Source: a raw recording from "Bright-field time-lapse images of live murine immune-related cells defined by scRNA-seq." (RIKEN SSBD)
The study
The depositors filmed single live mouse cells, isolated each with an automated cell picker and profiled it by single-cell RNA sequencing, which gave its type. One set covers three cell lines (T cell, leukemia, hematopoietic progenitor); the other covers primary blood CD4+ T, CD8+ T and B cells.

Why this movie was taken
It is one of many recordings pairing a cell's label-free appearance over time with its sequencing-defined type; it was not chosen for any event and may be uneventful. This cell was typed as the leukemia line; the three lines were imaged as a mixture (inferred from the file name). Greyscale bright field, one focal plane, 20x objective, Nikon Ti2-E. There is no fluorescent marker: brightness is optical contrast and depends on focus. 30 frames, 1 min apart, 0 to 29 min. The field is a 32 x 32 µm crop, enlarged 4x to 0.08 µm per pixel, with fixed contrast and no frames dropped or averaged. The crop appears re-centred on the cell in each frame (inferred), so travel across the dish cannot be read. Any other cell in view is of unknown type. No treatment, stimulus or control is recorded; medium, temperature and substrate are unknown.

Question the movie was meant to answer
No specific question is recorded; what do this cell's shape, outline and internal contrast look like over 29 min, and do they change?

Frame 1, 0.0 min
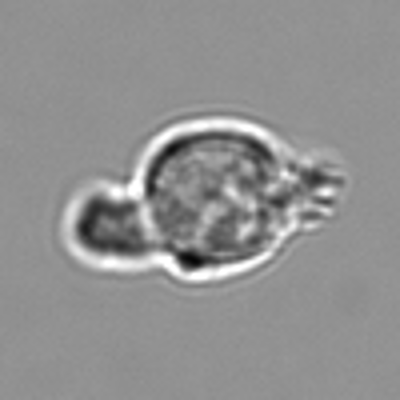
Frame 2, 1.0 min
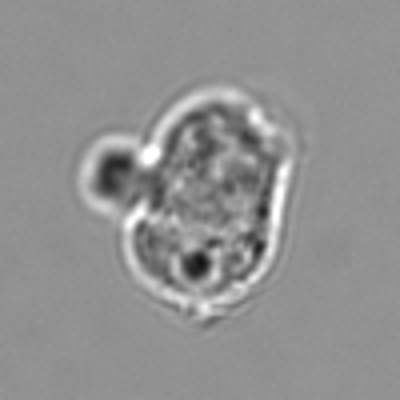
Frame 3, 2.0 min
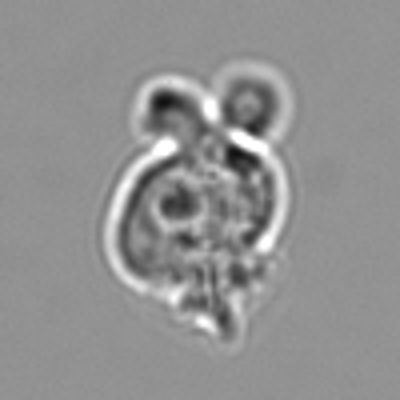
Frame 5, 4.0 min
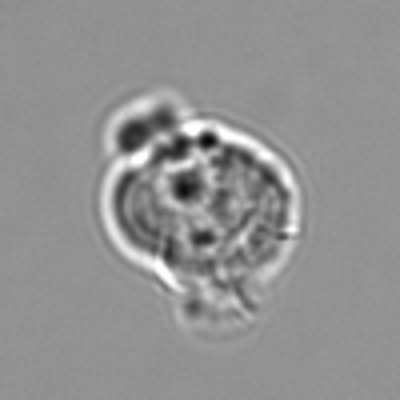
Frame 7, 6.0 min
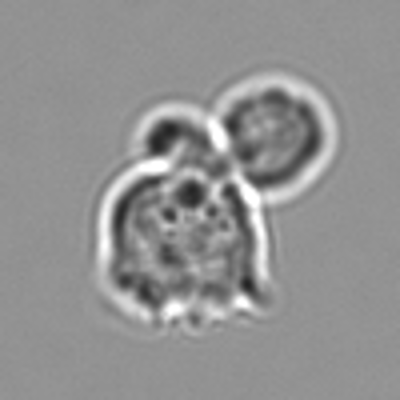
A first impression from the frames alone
One side lobe may persist almost the whole movie, far longer than an ordinary bleb. The notes often treat the lobes as blebs that come and go. Across the contact sheets, however, a lobe of similar size, with smooth, dark contents and a broad soft rim, is present in nearly every frame: beside the body at 0-7 min, at the junction of the two parts at 8-13 min, on the flank at 14-19 and 21-25 min, as a dark cap at 26-27 min and as a lobe at 28 min. Where its outline is missing or doubtful (20 and 29 min), a dark mottled patch lies inside the body outline, as if the lobe had rolled over or under the body. Ordinary blebs usually retract in a minute or two, so one object lasting about 28 min would be something else: a stable uropod-like knob, an anucleate fragment, an attached apoptotic body or a small adherent cell. Identity between 1-min frames is inferred.

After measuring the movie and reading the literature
A leukemia cell's side knob looks long-lived
In one mouse leukemia cell, a smooth rounded knob about 5 µm wide is seen in at least 27 of 30 one-minute frames, on the side away from the ruffled edge; it is most likely the rear knob (uropod) that crawling white blood cells normally carry, although frames a minute apart cannot prove it is always the same knob.

The decisive test, imaging fast enough to see that the knob never collapses between frames, cannot be run here. What follows is one cell in one movie.

The cell is very active: it rounds, stretches, becomes a dumbbell at 8-13 min and gathers again. Through this a smooth knob about 5 µm wide is on the outline in 27-28 of 30 frames by eye. It is lost at 20 and 29 min; at 20 min a mottled patch lies inside the outline. An automatic finder agrees with my position in 16 of 27 frames, above chance, but misses the rest. The observation holds. The movie also shows what a transient looks like: a 7 µm sphere beside the knob at 6 min is absent as a sphere a minute before and after.

That it is one object is inferred. Its hand-marked position drifts by a median 18 degrees a minute, but those marks followed it; the automatic order was weak, and stronger in a cell with changing protrusions.

The best evidence on its nature is layout. The ruffled edge lies at least 120 degrees away in 19 of 22 hand-marked frames, and in 14 of 18 fully automatic ones, against 5 of 24 in that protruding cell. Smooth knob at one end and ruffles at the other is the ordinary layout of a motile leukocyte. Travel is unreadable, so calling the knob the rear is inferred.

Continuity with the body is mixed. Toward the dumbbell neck no bright line is seen in five of five frames, unlike a touching pair in another movie. Toward the two compartments the path is clearly open only at 11 and 13 min (right side), with lines elsewhere, and a strong line at 28 min. An attached fragment is therefore not excluded.

Could the imaging make this? Single-plane projection can hide, overlap or merge lobes, and focus alters darkness, rim and interface. One-minute sampling could splice successive blebs into one. Re-centring removes travel but does not create a lobe. Frames are not repeated or averaged.

None of five other movies repeats a necked knob; one of three leukemia cells keeps a smooth pole by eye.

No source paper was found. The nearest work I opened films human leukemic T cells for 30 min and contrasts stable uropods with transient protrusions; B-leukemia cells also carry uropods, and persistent blebs are known as leading structures. Only a similar-looking case in an unlabelled mouse cell is added.

Verdict: a real knob, probably a single uropod (about 55%), with repeated blebbing at one site (22%) and an attached body (17%) as rivals. Mechanism is untested. Imaging every few seconds with a membrane dye and a CD44 or ezrin marker would settle it.

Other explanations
Recurrent blebbing at one weak cortical spot, about 22%: for, large swellings form right beside the lobe (frames 3, 7, 9-14, 17-19, 22-23) and 1-min sampling could hide collapse and regrowth; against, it is almost never caught retracted, though a high duty cycle would weaken this.
Attached small cell, anucleate fragment or apoptotic body, about 17%: for, it looks nearly closed off by eye at frames 24 and 26, has a strong interface at 29 (1.39), shows bright lines toward one or both parts at frames 10-11, and no opened cell repeats it; against, no bright line to the neck in frames 10-14 and an open path to the right part at 12 and 14, and its ordered position opposite the ruffles, although a passively attached body could also be swept to the rear.
Different objects at different times, about 6%: the gap at frame 21 cannot be bridged by size or rim.

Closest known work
Nearest: PMC2808253 (opened, passages): CCRF-CEM human T-leukemia cells filmed every 15 s for 30 min; a stable uropod sets the migration axis, and with nocodazole small uropod-like protrusions form only transiently and cells bleb. Same: leukemic cell, persistent rear knob versus transient protrusions, same duration. Differs: human, CXCL12 on ICAM-1, markers used. Left as new: only that one unlabelled mouse leukemia cell shows a similar-looking knob.
PMC9763939 (opened, passages): B-leukemia line MEC-1 with pronounced uropods; human, confined.
PMC7010256 (opened, passages): CLL cells with leading edge and uropod, partly spontaneous; human primary cells, population counts.
PMC3619129 (opened, passages): active ezrin gives front ruffles and a rear uropod, sometimes enlarged; transfected T cells.
PMC9337749 (opened, passages): bleb growth takes tens of seconds; some cells keep a large non-retracting leading bleb. Differs: this lobe lies opposite the ruffles.
PMC4328143 (opened, passages): zebrafish stable-bleb cells with a large spherical front, not a small side knob.

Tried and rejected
Angular order as proof of identity: weak automatically and stronger in a transiently protruding cell. Granule-lobe distance as a rigid-rotation marker: 9.8-10.0 µm in frames 23-26, but limited by cell size, contradicted in angle between frames 24 and 25, and the granule moves freely at 8-18. Projected area falls from 308 to 151 µm2, but overlap and halo make it unusable as volume. Interface brightness as proof of continuity: depends on path and focus. A bleb duration was sought in PMC4632591 without a match, so the usual 1-2 min bleb life rests on general knowledge.

